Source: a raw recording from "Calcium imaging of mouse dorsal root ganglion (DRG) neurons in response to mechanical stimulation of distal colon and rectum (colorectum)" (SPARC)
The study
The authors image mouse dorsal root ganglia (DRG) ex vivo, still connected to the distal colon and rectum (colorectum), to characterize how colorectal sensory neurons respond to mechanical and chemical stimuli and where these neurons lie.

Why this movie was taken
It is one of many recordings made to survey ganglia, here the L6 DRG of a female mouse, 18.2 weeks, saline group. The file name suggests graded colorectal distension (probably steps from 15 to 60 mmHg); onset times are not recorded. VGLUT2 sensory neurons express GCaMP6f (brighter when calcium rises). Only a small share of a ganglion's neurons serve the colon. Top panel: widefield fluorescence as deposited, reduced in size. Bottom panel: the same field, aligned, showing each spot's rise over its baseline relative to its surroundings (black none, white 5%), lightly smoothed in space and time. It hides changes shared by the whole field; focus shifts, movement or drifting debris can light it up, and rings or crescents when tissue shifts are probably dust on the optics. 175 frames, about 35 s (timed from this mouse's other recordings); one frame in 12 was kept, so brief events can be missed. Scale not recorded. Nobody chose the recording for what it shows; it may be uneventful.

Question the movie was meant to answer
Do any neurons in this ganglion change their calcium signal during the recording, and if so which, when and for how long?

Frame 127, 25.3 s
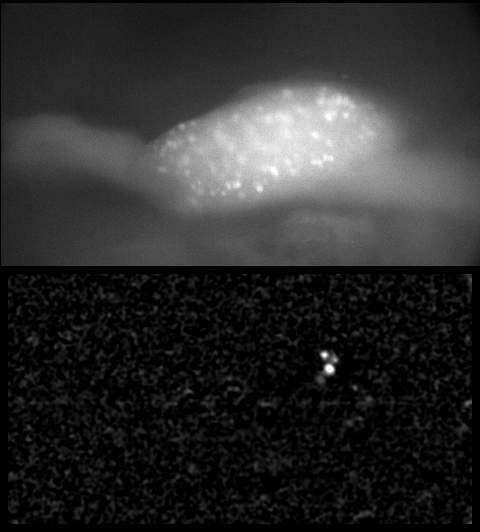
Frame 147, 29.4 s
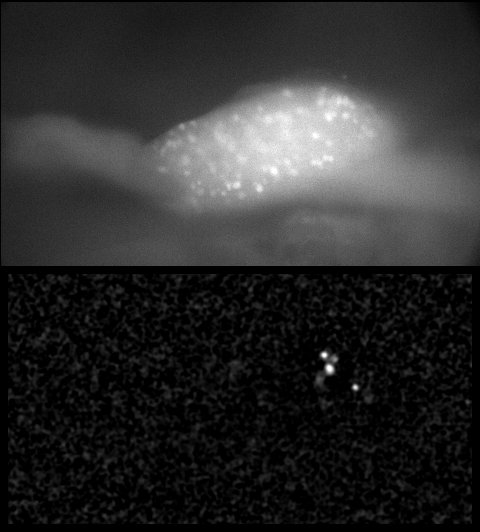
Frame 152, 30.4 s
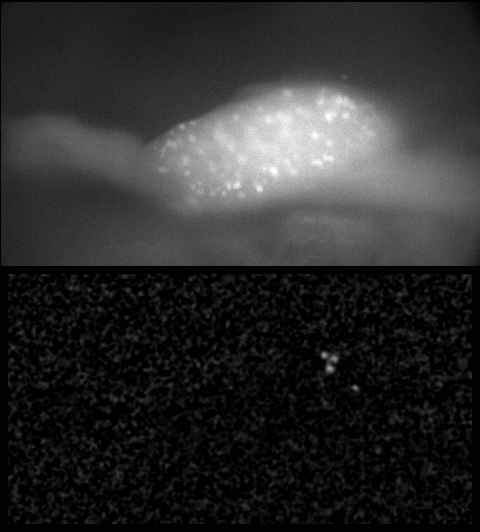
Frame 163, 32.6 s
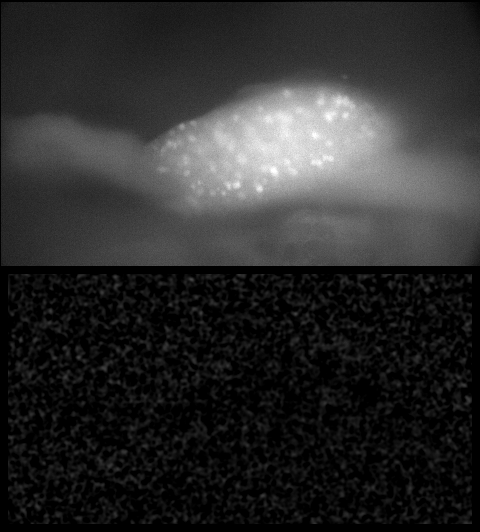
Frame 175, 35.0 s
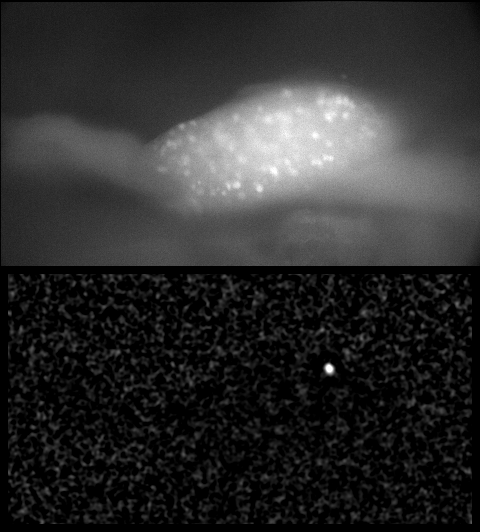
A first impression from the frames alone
One neuron fires alone, at its maximum, about four seconds after the last displacement ended. Seen: the whole cluster is at noise level at 32.0 to 33.0 s. The lower soma alone is then bright at 34.0 s and at the map's ceiling at 35.0 s, round and in place, while the upper and third somata and the outside speck stay dark. The notes measure about 10%, equal to its strongest stimulated bout. Inference: the neuron re-enters strong firing without its neighbours and without a tissue shift. Candidates are after-discharge, ongoing activity, a spontaneous colorectal contraction that only this afferent senses, or spikes arising in the ganglion or the cut central end. The similar amplitude may mean that soma calcium or the indicator has a ceiling here, so equal brightness need not mean equal firing.

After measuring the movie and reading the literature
One gut-sensing neuron switches on without its neighbours
About 3.7 seconds after the strongest stretch of the gut appears to have ended, one sensory neuron lit up again by itself; because the same cell is also lit before its neighbours respond in two of four other recordings of this ganglion, it probably has its own ongoing activity, although a small unrecorded gut movement cannot be ruled out.

What cannot be tested comes first: gut pressure and motility were not logged, no nerve was blocked, and the file ends while the signal is still rising. The cause is therefore inferred.

The event itself is real. In raw fluorescence the lower soma is at baseline at 33.0 s, then climbs for eleven frames to 10.6%, about its strongest distension response of 10.4%. Upper, third and outside cells stay within about 1% of baseline. None of 389 other positions changes by more than 1.3%, against 8.3% here. Unaligned frames and un-normalised brightness show the same rise, so projection, alignment or smoothing did not create it. A scan of the ganglion finds only this soma re-activating: 1 of 7 spots active during the steps, and 0 of 8 and 0 of 7 in the two other distension movies.

Alignment borders move in 5-s blocks at the same times in three distension movies, the largest ending at about 29.3 s, consistent with the paper's 5-s steps. The rise starts about 3.7 s later with no displacement step.

The same soma is active before its neighbours respond in 2 of 4 other recordings of this ganglion. In Lyr1_3 it is on from frame 1 (+8.3%, beyond all 374 null positions) and off by 18.5 s, while neighbours begin at about 5 s. In Lyr3_2 it is up 3.9% at 2.2 s and 6.0% at 4.2-5.0 s with the upper soma flat. The simplest account is that this distension-sensitive cell also has ongoing activity, one bout of which began here.

Several measurements go against that reading or limit it. Lyr2_2 and Lyr2_3 show no such bout, only brief transients of about 3% in the latter. Neither other distension movie re-ignites after the last step. The cell otherwise follows distension (correlation with the upper soma +0.46 to +0.73). Its rise here is slower than at a step, and the tissue is still creeping back, which would suit a small contraction sensed by this ending alone. File order and gaps are unknown. After-discharge is less likely but not excluded.

The first reader listed ongoing activity among its candidates and was right that equal brightness need not mean equal firing. A special link to the end of distension is not supported.

The paper does not discuss unstimulated activity, and its sample was young males. The nearest opened work is irregular spontaneous firing with pauses in human rectal nerves, with spontaneous soma calcium activity in about 10% of lumbar neurons of control mice. What remains new is one more case, in one cell of one ganglion.

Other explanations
1. Local colorectal contraction or residual fluid movement sensed by this ending alone (about 22%). For: Methods mention no relaxant, nothing logs gut motion, tissue is still slowly returning, the ramp is slower than at step onset; it could also explain the early activity in the other movies. Against: no displacement step at 33 s and the co-responding neurons are silent; a small contraction need not move the ganglion, so not excluded.
2. Late after-discharge of the last step (about 12%). For: 3.7 s after step end, following four graded bouts. Against: back to baseline first; absent after the same step in 2 of 2 other distension movies; similar activity before neighbours respond in Lyr1_3 and Lyr3_2. The order of and gaps between files are unknown.
3. Focus change, movement, debris, alignment or display clipping (under 3%). Against: unclipped, present in unaligned frames, fixed centroid, flat ring and neighbours, 0 of 389 null positions.
4. Calcium entry or release without spikes, or damage (about 3%). Against: in Lyr1_3 it falls back to the same floor, and it still responds in Lyr3_2. Not tested directly.
5. Equal brightness means equal firing: not supported; the source paper says large GCaMP6f transients are not reliable measures of activity.

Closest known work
Nearest: PMC5298880 (opened, passages): irregular spontaneous firing in 24 of 28 human rectal nerve trunks, with quiet periods up to 30 s. Same: unprompted rectal afferent activity with pauses; differs: human, multiunit, nerve recording. PMC11017743 (opened, passages): spontaneous DRG soma calcium activity in vivo, about 10% of neurons in control mice and 31.5% after CFA. Same: soma readout; differs: L4, GCaMP6s, lidocaine used to define activity; it also says such activity is rare in healthy individuals. PMC3791392 (opened, passages): ongoing calcium discharge in mouse rectal afferent endings under maintained stretch with muscle and enteric transmission blocked; differs: stretch held, endings not somata. PMC7991386 (opened, source): same preparation and step protocol; silent on unstimulated firing. PMC6513768 (opened, passages): same lab's L5-S1 GCaMP6f, 5-s steps; a spike gives >3%, signal returns within 1-2 s; term search found nothing on spontaneous or after-discharge. PMC3081829 (abstract only): ectopic firing in injured DRG neurons, a mechanism not tested here. Left as new: only that one distension-responsive mouse L6 soma is also active at full amplitude without its co-responders.

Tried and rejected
Display clipping as cause of 'equal to maximum': rejected, raw F is unclipped. Alignment or ring normalisation: rejected, same rise in unaligned frames and without the ring. Motion at about 33 s: x alignment flickers between two states until 33.2 s, close to onset, but by under 0.2 display px and also at 30-33 s while the soma is quiet or falling. A different neighbouring cell: rejected, same pixel as in the stimulated bouts. Temporal smoothing in the map and keeping one frame in 12: cannot create a ten-frame rise in the unsmoothed raw panel, but hides single spikes and the true onset. Widefield: out-of-focus light from a cell above or below cannot be excluded, though spot size and place match the stimulated bouts. Border width failed as a proxy in the shear movies, where all edges change with brightness, so shear timing rests on neighbours. Movie 20200917: dominated by shifts and noise, no clear test. Ten literature searches found no exact match.

